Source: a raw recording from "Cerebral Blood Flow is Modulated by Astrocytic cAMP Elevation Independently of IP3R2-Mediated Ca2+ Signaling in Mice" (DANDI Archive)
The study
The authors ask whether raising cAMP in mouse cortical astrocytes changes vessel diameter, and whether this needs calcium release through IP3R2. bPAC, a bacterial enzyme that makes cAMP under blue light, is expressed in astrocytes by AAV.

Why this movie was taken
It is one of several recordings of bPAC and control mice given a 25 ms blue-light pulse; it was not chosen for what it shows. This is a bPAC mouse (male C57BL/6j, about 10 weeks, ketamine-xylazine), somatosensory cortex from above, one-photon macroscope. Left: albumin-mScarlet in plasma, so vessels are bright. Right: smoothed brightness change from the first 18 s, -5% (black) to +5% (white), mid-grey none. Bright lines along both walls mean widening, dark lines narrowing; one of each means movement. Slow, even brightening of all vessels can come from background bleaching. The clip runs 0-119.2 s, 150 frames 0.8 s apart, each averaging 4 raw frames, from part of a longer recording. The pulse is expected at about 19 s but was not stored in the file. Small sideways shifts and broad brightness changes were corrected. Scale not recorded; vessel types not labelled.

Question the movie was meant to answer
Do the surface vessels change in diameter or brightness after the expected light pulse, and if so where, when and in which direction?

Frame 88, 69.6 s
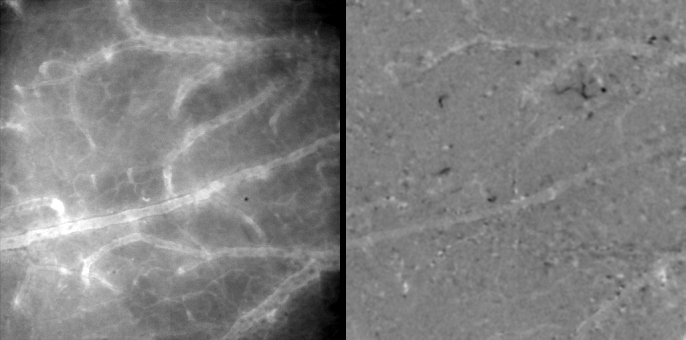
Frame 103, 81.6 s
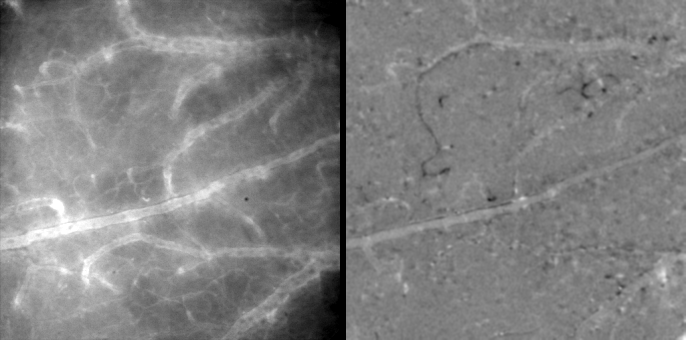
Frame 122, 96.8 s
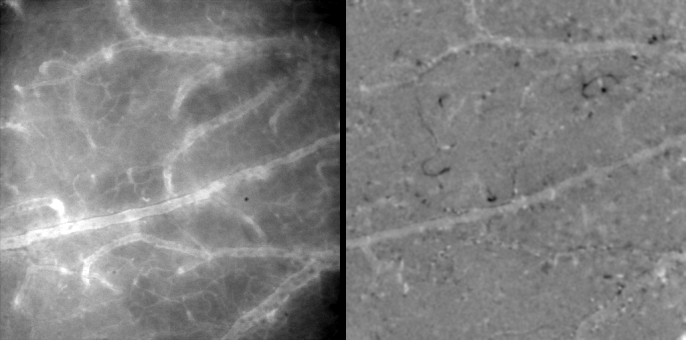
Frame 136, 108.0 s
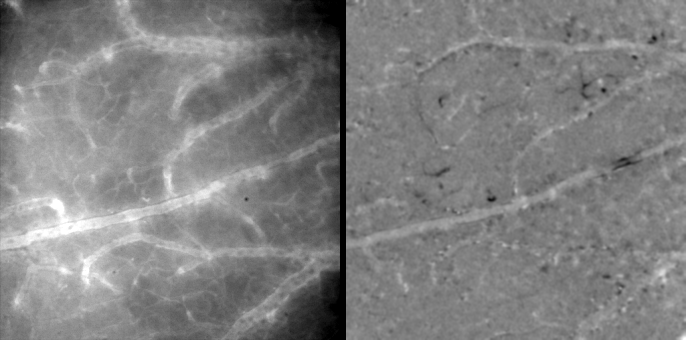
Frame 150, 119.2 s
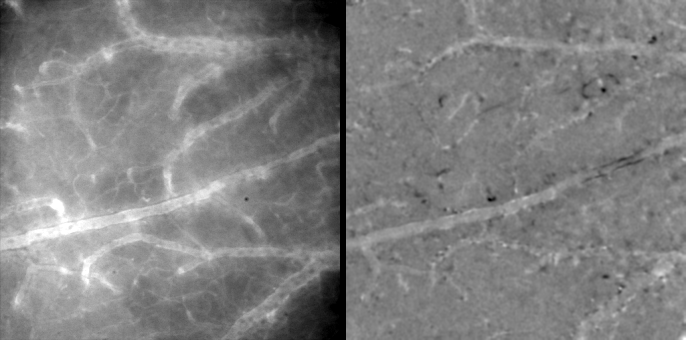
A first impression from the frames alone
One arterial stretch constricts and stays tight while the rest of the vessel keeps cycling. Two dark streaks appear along this stretch from 100.8-104 s, its lumen dims, and the streaks persist and lengthen to 119.2 s. At 115.2 s the rest of the artery has bright wall lines, meaning it is wide, while this stretch stays narrow. In a muscle-lined vessel coupled through gap junctions, tone is usually shared over distance, so a sharply bounded, sustained narrowing is unusual. Inference: a small group of smooth muscle cells contracted locally, or a branch-point sphincter or a local perivascular signal acted there. It starts about 80 s after the expected pulse, so a link to cAMP is weak.

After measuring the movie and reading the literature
One spot on a brain vessel clamps down
In one anaesthetised mouse, once in a two-minute clip, a short stretch of a surface brain vessel narrowed by about a quarter to two fifths, the narrowing spread a short way in both directions, and its centre partly reopened four times while the vessel on either side stayed open.

The cause cannot be tested here: the plasma dye shows where blood plasma is, not muscle, clot or flow. What follows is one event in one mouse.

A straight surface vessel, probably an arteriole, behaves for 100 s as one tube with small shared width changes. Then a stretch just beyond its bulge breaks away. Dimming begins near x 274 at 100.8 s and extends both ways in steps, reaching x 296 by 107 s and x 248 by 112 s. The fitted diameter falls at 3 of 4 positions, by 39, 30 and 24%; the fourth fit failed and points the other way. None of 3 flanking positions narrows, and two widen by 8-9%. The pinch can be seen directly in the left panel.

The first reader was right about place, time and persistence. The stretch does not, however, stay evenly tight: its centre partly reopens four times, without regaining its earlier brightness. Four reopenings do not establish a rhythm.

Some measurements cut against a simple concentric squeeze. Both tracked edges move inward at only one position, with mainly one edge moving at others. Lost signal matches lost diameter closely at 1 of 3 positions, and background below the stretch also dims. The half-maximum tracker gave no narrowing or widening at two positions where it was unreliable.

A small local spasm remains the best reading (about 65%, inferred), helped by the deep dips this site showed earlier. An unlabelled clot that sheds is the main rival (about 20%).

Averaging four raw frames, resizing, and the smoothed change panel could not easily create a pinch that lasts 18 s in one place of the left panel. Averaging could alias a faster rhythm into the reopenings, and the excerpt hides recovery and any earlier event. Local registration was stable, but sharpness was measured elsewhere in the field.

By eye, none of 5 other movies (2 bPAC, 3 control) shows a sustained pinch of a large trunk. The automatic detector is not specific: o3 and o5 scored higher than the event, at sites that proved to be debris. Thin vessels in o3 and o5 do darken locally. Being in 1 of 3 bPAC movies, 80 s after an unverified pulse, it gives no support to a cAMP effect.

The source paper was not found; only its record was read. Local pial constriction is known when imposed by laser-driven mural cells (PMC9481242) or after bleeding (PMC8395146). What is left as new is the filmed onset, spread and partial reopening of one unprovoked event. The unaveraged later frames of this recording are the next test.

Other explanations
1. Unlabelled platelet or leukocyte clot lining the wall and shedding; about 20%, not excluded. For: would also give paired dark lines and brief reopenings; uneven edge movement; excess signal loss at x 290-296. Against: spreads both ways along the vessel, tapers, and lies where width already varied most. Test needed: platelet or wall label.
2. Compression or tissue movement at the neighbouring bulge, possibly a crossing vessel; about 7%. For: location; edges at x 276-280 shift the same way in the tracker; background below dims. Against: local registration stable, flanks open.
3. Red-cell-rich streams in an unchanged lumen; about 4%. For: excess signal loss at 290-296. Against: the outline pinches in the raw panel.
4. Local focus or processing artefact; about 2%. Against: neighbouring stretches stay clear; focus was not measured at the site itself.
5. Capillary branch-point sphincter; about 2%. Against: published sphincters lie at the first capillary branch (abstract), not along a 50 px stretch of a trunk.
The reopenings alone could be pressure or breathing acting on a soft narrow lumen, aliased by 0.8 s averaging.

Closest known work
Nearest opened: PMC9481242. Light-driven mural cells give sharply local constriction of mouse pial arterioles, spreading about 25-75 um with laser power; vessel injury can constrict vessels even without opsin. Same: local narrowing on an open trunk. Differs: imposed by a focused laser; here no local stimulus is known.
PMC8395146 (opened): pearl-string, bottleneck and global spasms of pial arterioles after subarachnoid haemorrhage, imaged before and 3 h after. Same: focal narrowing ending in near-normal diameter. Differs: needs bleeding; onset not filmed.
PMC4188025 (opened): mouse ear arterioles show isolated spontaneous constrictions and oscillations up to 0.25 per s. Same: unprovoked constriction, similar rate. Differs: another organ, awake, spatially uniform muscle calcium.
PMC6971292 (abstract only): precapillary sphincters; different site.
Left as new: only the filmed onset, two-way spread and partial reopenings of one unprovoked pinch on a brain surface vessel.

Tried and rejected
Fixed-threshold widths (down to 0.43 of baseline) exaggerate narrowing when the lumen dims. The half-maximum tracker was unstable at x 290-308 and gave opposite results at 276-280 and 290-296. The chord fit was unusable at 276-280. A first detector returned nothing; its replacement is not specific, since other movies scored higher. My earlier wording of symmetric walls, matched signal loss everywhere and unchanged background was too strong and is withdrawn. Searches on segmental spasm, sausage-string and thrombus gave no closer match. No tool calls remain for a local focus test or the uninspected hits.

